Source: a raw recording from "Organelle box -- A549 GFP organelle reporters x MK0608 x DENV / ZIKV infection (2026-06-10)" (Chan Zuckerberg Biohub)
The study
Live human A549 lung adenocarcinoma cells carrying one GFP organelle marker and one mCherry virus reporter are imaged with or without dengue or Zika virus, and with MK-0608 (a chemical inhibitor of viral genome replication) or its solvent DMSO. The collection allows organelles and reporters to be compared across these arms.

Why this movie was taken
It is one of 9 fields of the uninfected, DMSO (vehicle) control, well 07; fields may overlap and are not independent replicates. Top left: GFP-G3BP1 (stress granule marker), maximum projection that may not span the whole cell depth. Top right: label-free phase, one plane. Bottom left: mCherry pAL40, a dengue infection sensor; from general knowledge, such sensors are anchored in the endoplasmic reticulum and move into the nucleus once cut by the viral protease. Bottom right: merge, GFP green, mCherry magenta. Spinning-disk confocal, 0.352 µm per pixel. Only 4 frames, at 0, 6, 12 and 18 h after the first, so cells can move, divide or detach unseen. Fixed contrast, gamma 0.7; the brightest parts can saturate. No bleaching, drift or focus correction.

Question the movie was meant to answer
Without virus or drug, how are G3BP1 and the sensor distributed in the cells, and do their distribution, brightness or the cell layer change over 18 h?

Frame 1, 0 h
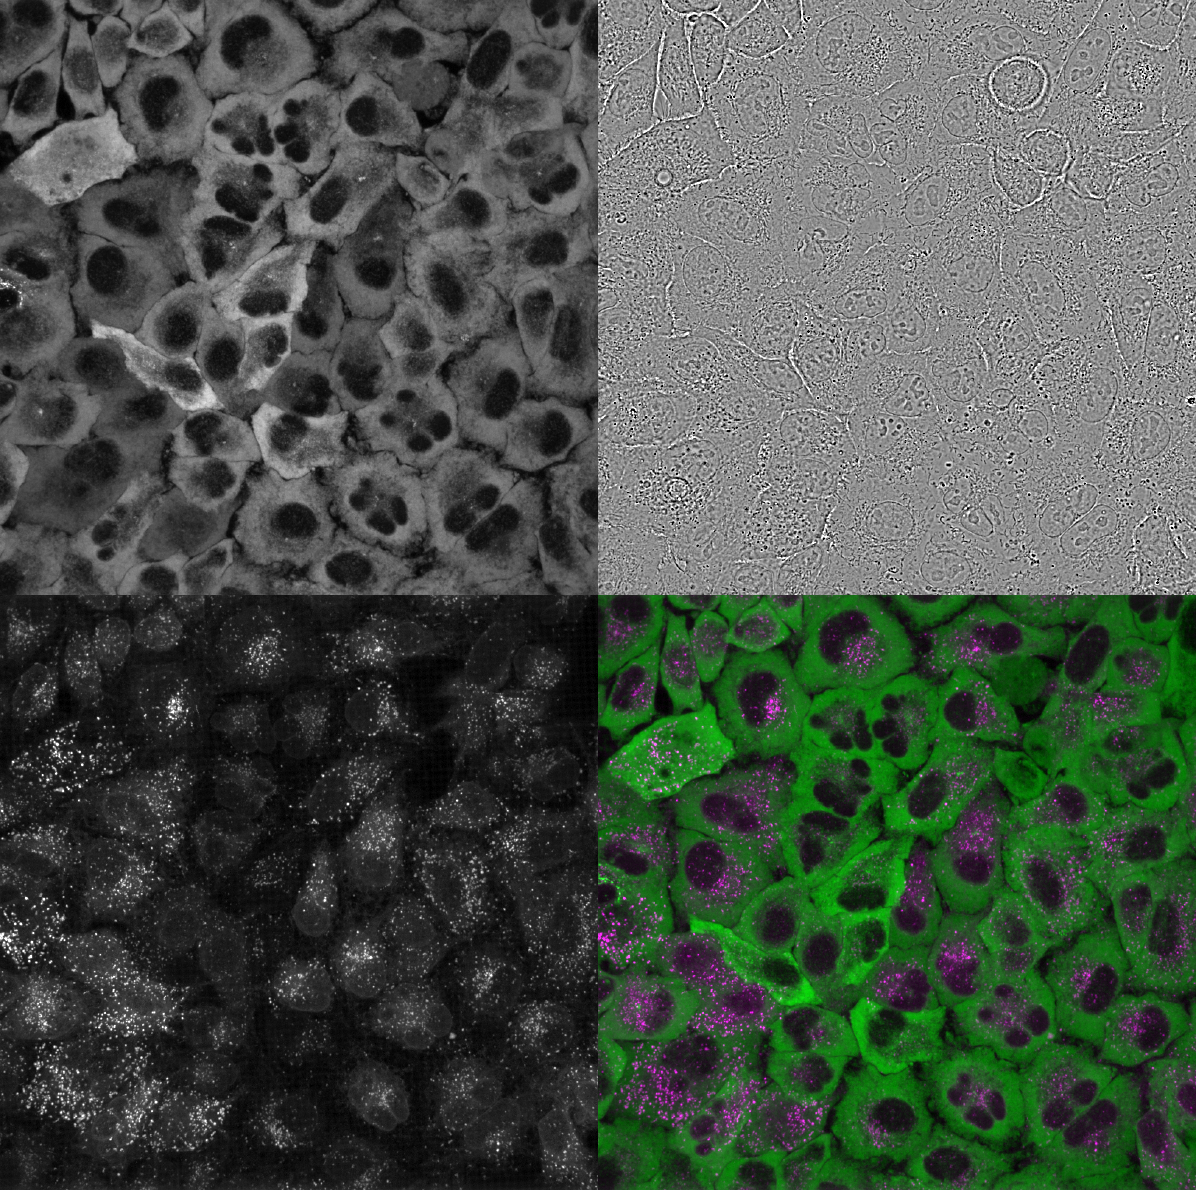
These A549 cells form a nearly confluent epithelial layer that should be free of viral protease, so this arm shows what both reporters do without infection. G3BP1 is an RNA-binding protein that normally stays dispersed in the cytoplasm. When stress stalls translation, mRNA released from polysomes lets it condense into stress granules (PMC10824102), a response flaviviruses are known to interfere with. Here GFP-G3BP1 fills the cytoplasm smoothly and is largely excluded from nuclei, so most cells show no obvious stress granule response. The few bright specks, including a cluster around a nucleus cut off by the edge of the field, are too sparse to identify. A few cells carry much more G3BP1 than their neighbours, probably from uneven expression, without forming granules.

The sensor sits mostly in puncta, often gathered beside the nucleus, over a weak diffuse signal that brightens into a thin rim around many nuclei. The rim fits protein still held in the nuclear envelope and nearby ER, where similar sensors sit until the viral protease frees them to enter the nucleus (PMC9640912). The puncta may be lysosomes, where mCherry tags can persist after their fusion partner is lost (PMC10085801), or sensor aggregates. Weak signal over nuclei sets the background against which cleavage would have to be judged.

Many cells have lobed or multiple nuclei, suggesting earlier division errors. One sharply round cell with almost no sensor has G3BP1 spread evenly with no nuclear shadow, so it is probably in mitosis, its nuclear envelope dissolved.

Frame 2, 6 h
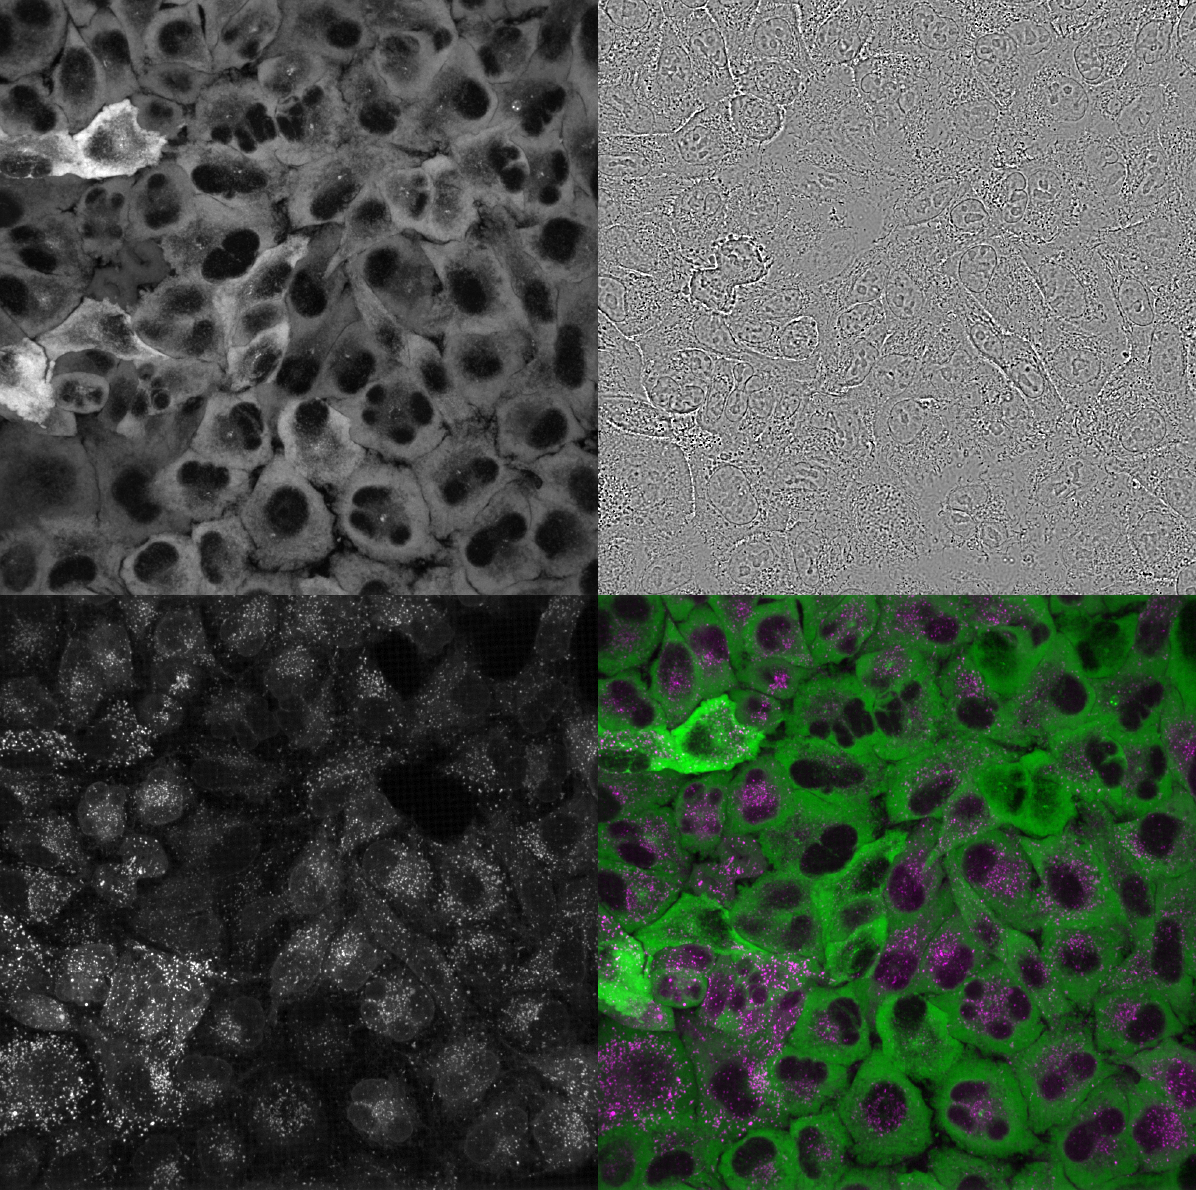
The layer is dividing as well as rearranging, while its reporter baseline largely holds. A cell with dim G3BP1 and a blebbing outline is splitting in two: a furrow pinches its middle, and in each half G3BP1 is excluded from a curved band facing the other, as expected for separated chromosome sets. Its sensor puncta are shared between both halves. Bubbling at the surface is common in cytokinesis, when the cortex loosens at the poles, so it need not mean death.

The round cell is gone from its former site, and two separate cells with almost no sensor now flank it. They are probably its daughters, which would confirm that it was in mitosis at 0 h. Where a compact cell with almost no sensor lay, two more now sit face to face, again probably daughters. Low expression seems to be inherited, and such cells could not report infection.

Other cells barely move, including one with four nuclear lobes or nuclei, or shift past neighbours, so the epithelium is intact but not static. G3BP1 remains diffuse with only scattered specks, which argues against widespread stress granule assembly at either time point. A few cells are now much brighter without granules; higher expression, cell shape or arrival from outside the field could explain them. The sensor is still punctate, with a faint rim at many nuclei and no shift into them, as expected without viral protease.

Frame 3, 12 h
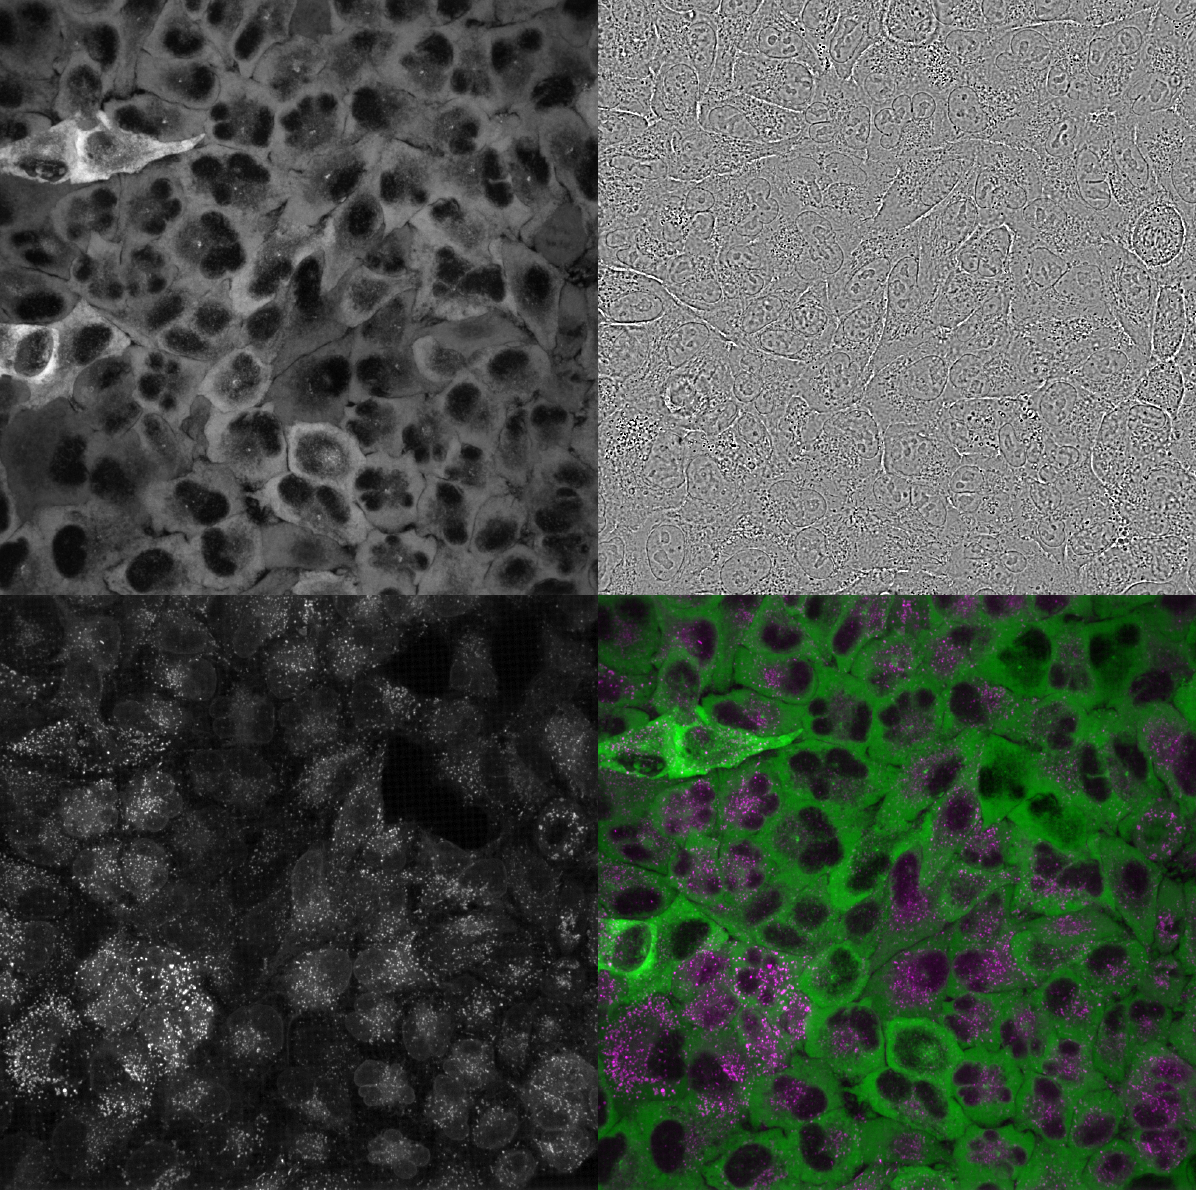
The layer has become more tightly packed, with division as a visible contributor, while both reporters keep their baseline pattern. At the site of the cell that was splitting at 6 h, two sensor-bearing cells now lie side by side, most likely its daughters, so that cell completed division rather than dying. Each has several small nuclear lobes, which suggests that the lobed nuclei common in this line can form as nuclei rebuild after mitosis; abnormal nuclear shape does not need infection.

More cells are in mitosis. A round cell near the right edge has G3BP1 throughout with no nuclear shadow, crossed by darker bands that fit a chromosome plate or two sets just parting, and its sensor puncta ring the centre. Another round cell at the top edge has the same even G3BP1, so it is probably in mitosis too. More, smaller cell profiles fill the centre and right, and many of the dark crevices between cells have closed; inward migration may add to this.

G3BP1 remains diffuse with sparse specks, so there is still no widespread stress granule response. One bright cell is rounder with signal over its nucleus, probably cytoplasm in projection. The sensor stays punctate without clear nuclear accumulation, and the strongest group of cells still carries coarse puncta. The sensor-poor pair is more spread out and still adjacent, compatible with daughters but not proof.

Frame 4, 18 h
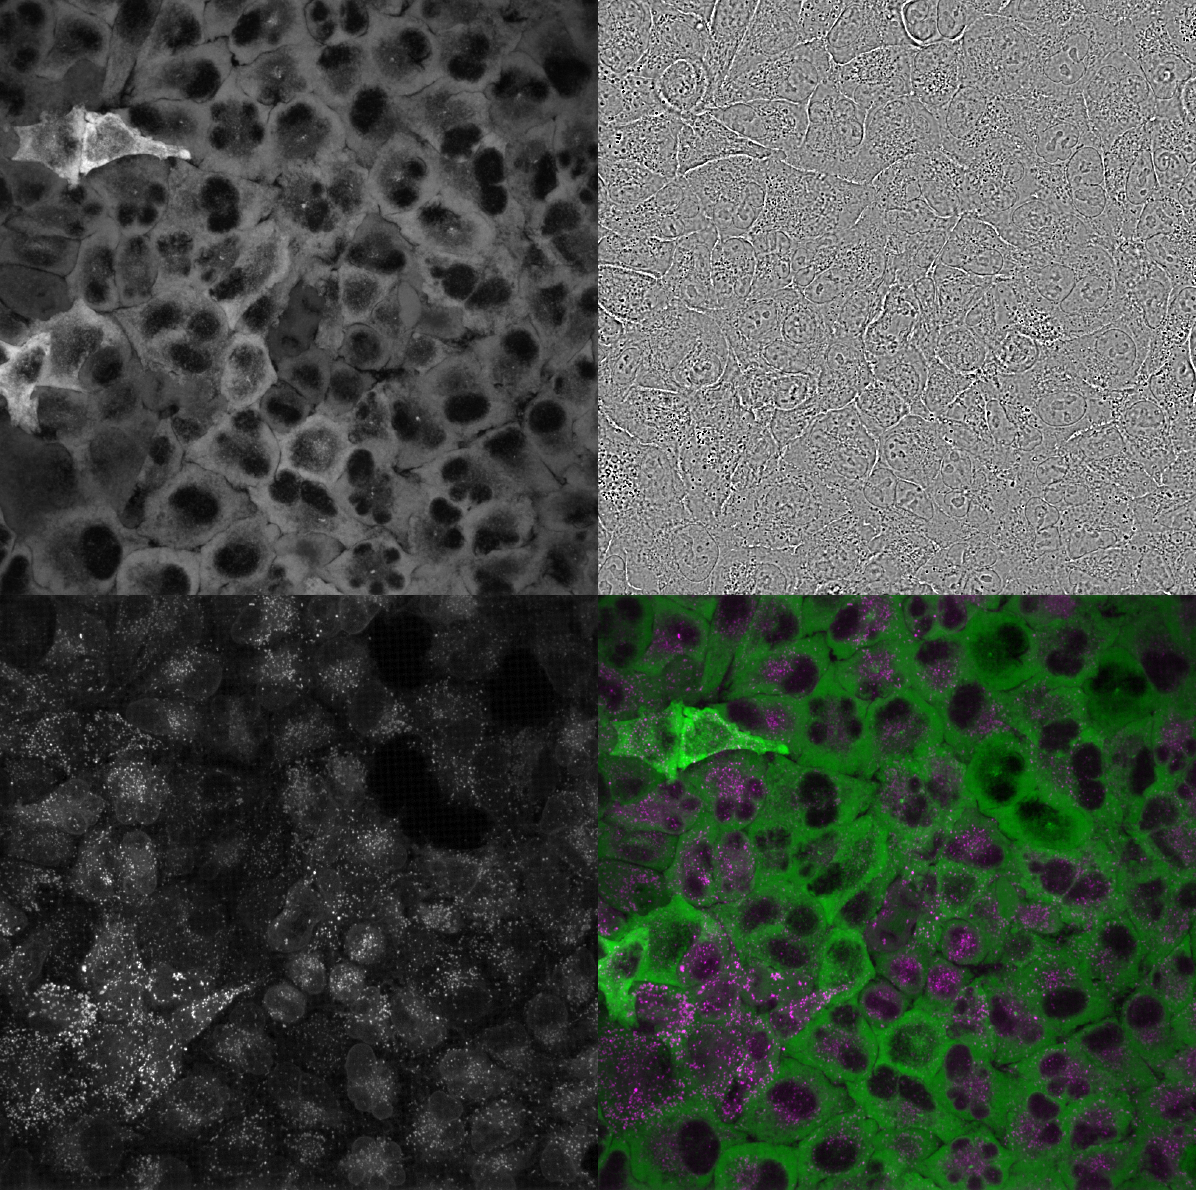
Cells keep dividing and exchanging positions within an intact layer. Both round cells of 12 h have probably finished mitosis: two adjoining cells with re-formed nuclei now lie at each site, the top-edge pair still rounded. Near the centre, where a broad, G3BP1-dim cell and a similar neighbour lay, four small, rounded, G3BP1-dim cells now cluster, which fits two ordinary divisions, though arrival from nearby is possible. Beside them an elongated dim cell holds two separate, opposed bands that exclude G3BP1, so it is in anaphase or telophase. A round cell near the upper left, even in G3BP1 and without a nuclear shadow, is probably in mitosis too.

G3BP1 stays diffuse with sparse specks, so there is no sign that vehicle provokes a widespread stress granule response at the four sampled times. Typical cytoplasmic brightness is about a fifth lower than at 0 h, which bleaching, thickness or expression could explain.

The sensor remains punctate overall, with a faint rim around many nuclei as before. Its diffuse signal also covers the nuclear area in several compact, probably newly divided cells. Overlying ER in rounded cells, or sensor caught in the nucleus as it rebuilds, could explain this without viral protease; the cytoplasm keeps its sensor, unlike wholesale release. The sensor-rich group now extends a tapered edge, while the sensor-poor pair stays adjacent.

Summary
Uninfected A549 cells keep a cohesive epithelial layer that grows by division while cells move past one another. Probable mitoses appear in every frame: a round cell at 0 h, a furrowed one at 6 h, two round cells at 12 h, and a round cell and one with separated chromosome sets at 18 h. Pairs of likely daughters follow at or beside the earlier sites. No cell death is clearly seen. Crevices between cells were common at 0 h, and the layer was tighter, with more and smaller profiles, at 12 and 18 h.

G3BP1 stayed diffuse in the cytoplasm in all four frames, with only sparse specks, so the cells showed no widespread stress granule response. In mitosis it spread evenly through the cell. Its level varied strongly between cells.

The sensor remained mainly punctate and often perinuclear, possibly in lysosomes or aggregates, with a faint rim around many nuclei from 0 h onward that fits the nuclear envelope and nearby ER. Some compact cells also showed diffuse signal over the nuclear area, clearest at 18 h. Six-hour gaps hide most divisions and deaths.

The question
Mostly answered for this field. All four frames show diffuse, largely nucleus-excluded G3BP1 and a mainly punctate sensor, with no layer-wide change in either pattern. In a dengue-infected field of the same experiment, by contrast, the sensor fills most nuclei by 12 h and the cytoplasm empties, so the weak nuclear signal here does not resemble that response. Some infected cells there also carry many bright G3BP1 granules at 18 h, unlike these.

Typical cytoplasmic G3BP1 falls by about 22% over 18 h. A field of the same well falls by about 16%, and the infected field and an uninfected, drug-treated field by about 9%, so the decline is not specific to this arm; bleaching, focus, cell thickness and expression cannot be separated. Mean sensor signal changes little (about 4% lower), but its brightest puncta dim by about a fifth. The coarsest puncta stay in one group of cells. Crevices fall from roughly 4% of the area at 0 h to 3% at 12 h, then change little.

Projection and the lack of a nuclear marker leave weak nuclear sensor signal uncertain. Brief granules could be missed. One field cannot represent the well or isolate DMSO effects.

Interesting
1. Many cells have lobed or multiple nuclei at every time, and both likely daughters of the cell dividing at 6 h have several lobes at 12 h. Missegregation or nuclei rebuilding in separate pieces after mitosis could produce them; failed cytokinesis could add others. The shapes are clear, the cause is not. Test: label DNA and film every few minutes, alongside parental A549 cells.

2. Several cells with ordinary G3BP1 have almost no sensor. A compact one at 0 h is followed by an adjacent pair at 6 to 18 h, and a round, probably mitotic one by two cells flanking its site. They may be a clone that lost or silenced the sensor and would be invisible to infection scoring. I am confident of the low signal, less so of kinship. Test: sort sensor-low cells, measure transgene copies and expression, and stain for viral protein after infection.

3. Four small cells clustered near the centre at 18 h have sensor signal over their nuclei. They are probably daughters of two G3BP1-dim cells there at 12 h, with sensor trapped as nuclei rebuild, or they are thick cells viewed through overlying ER. Confidence in the cause is low. Test: optical sections with nuclear and ER markers after mitosis, plus a cleavage-resistant sensor.

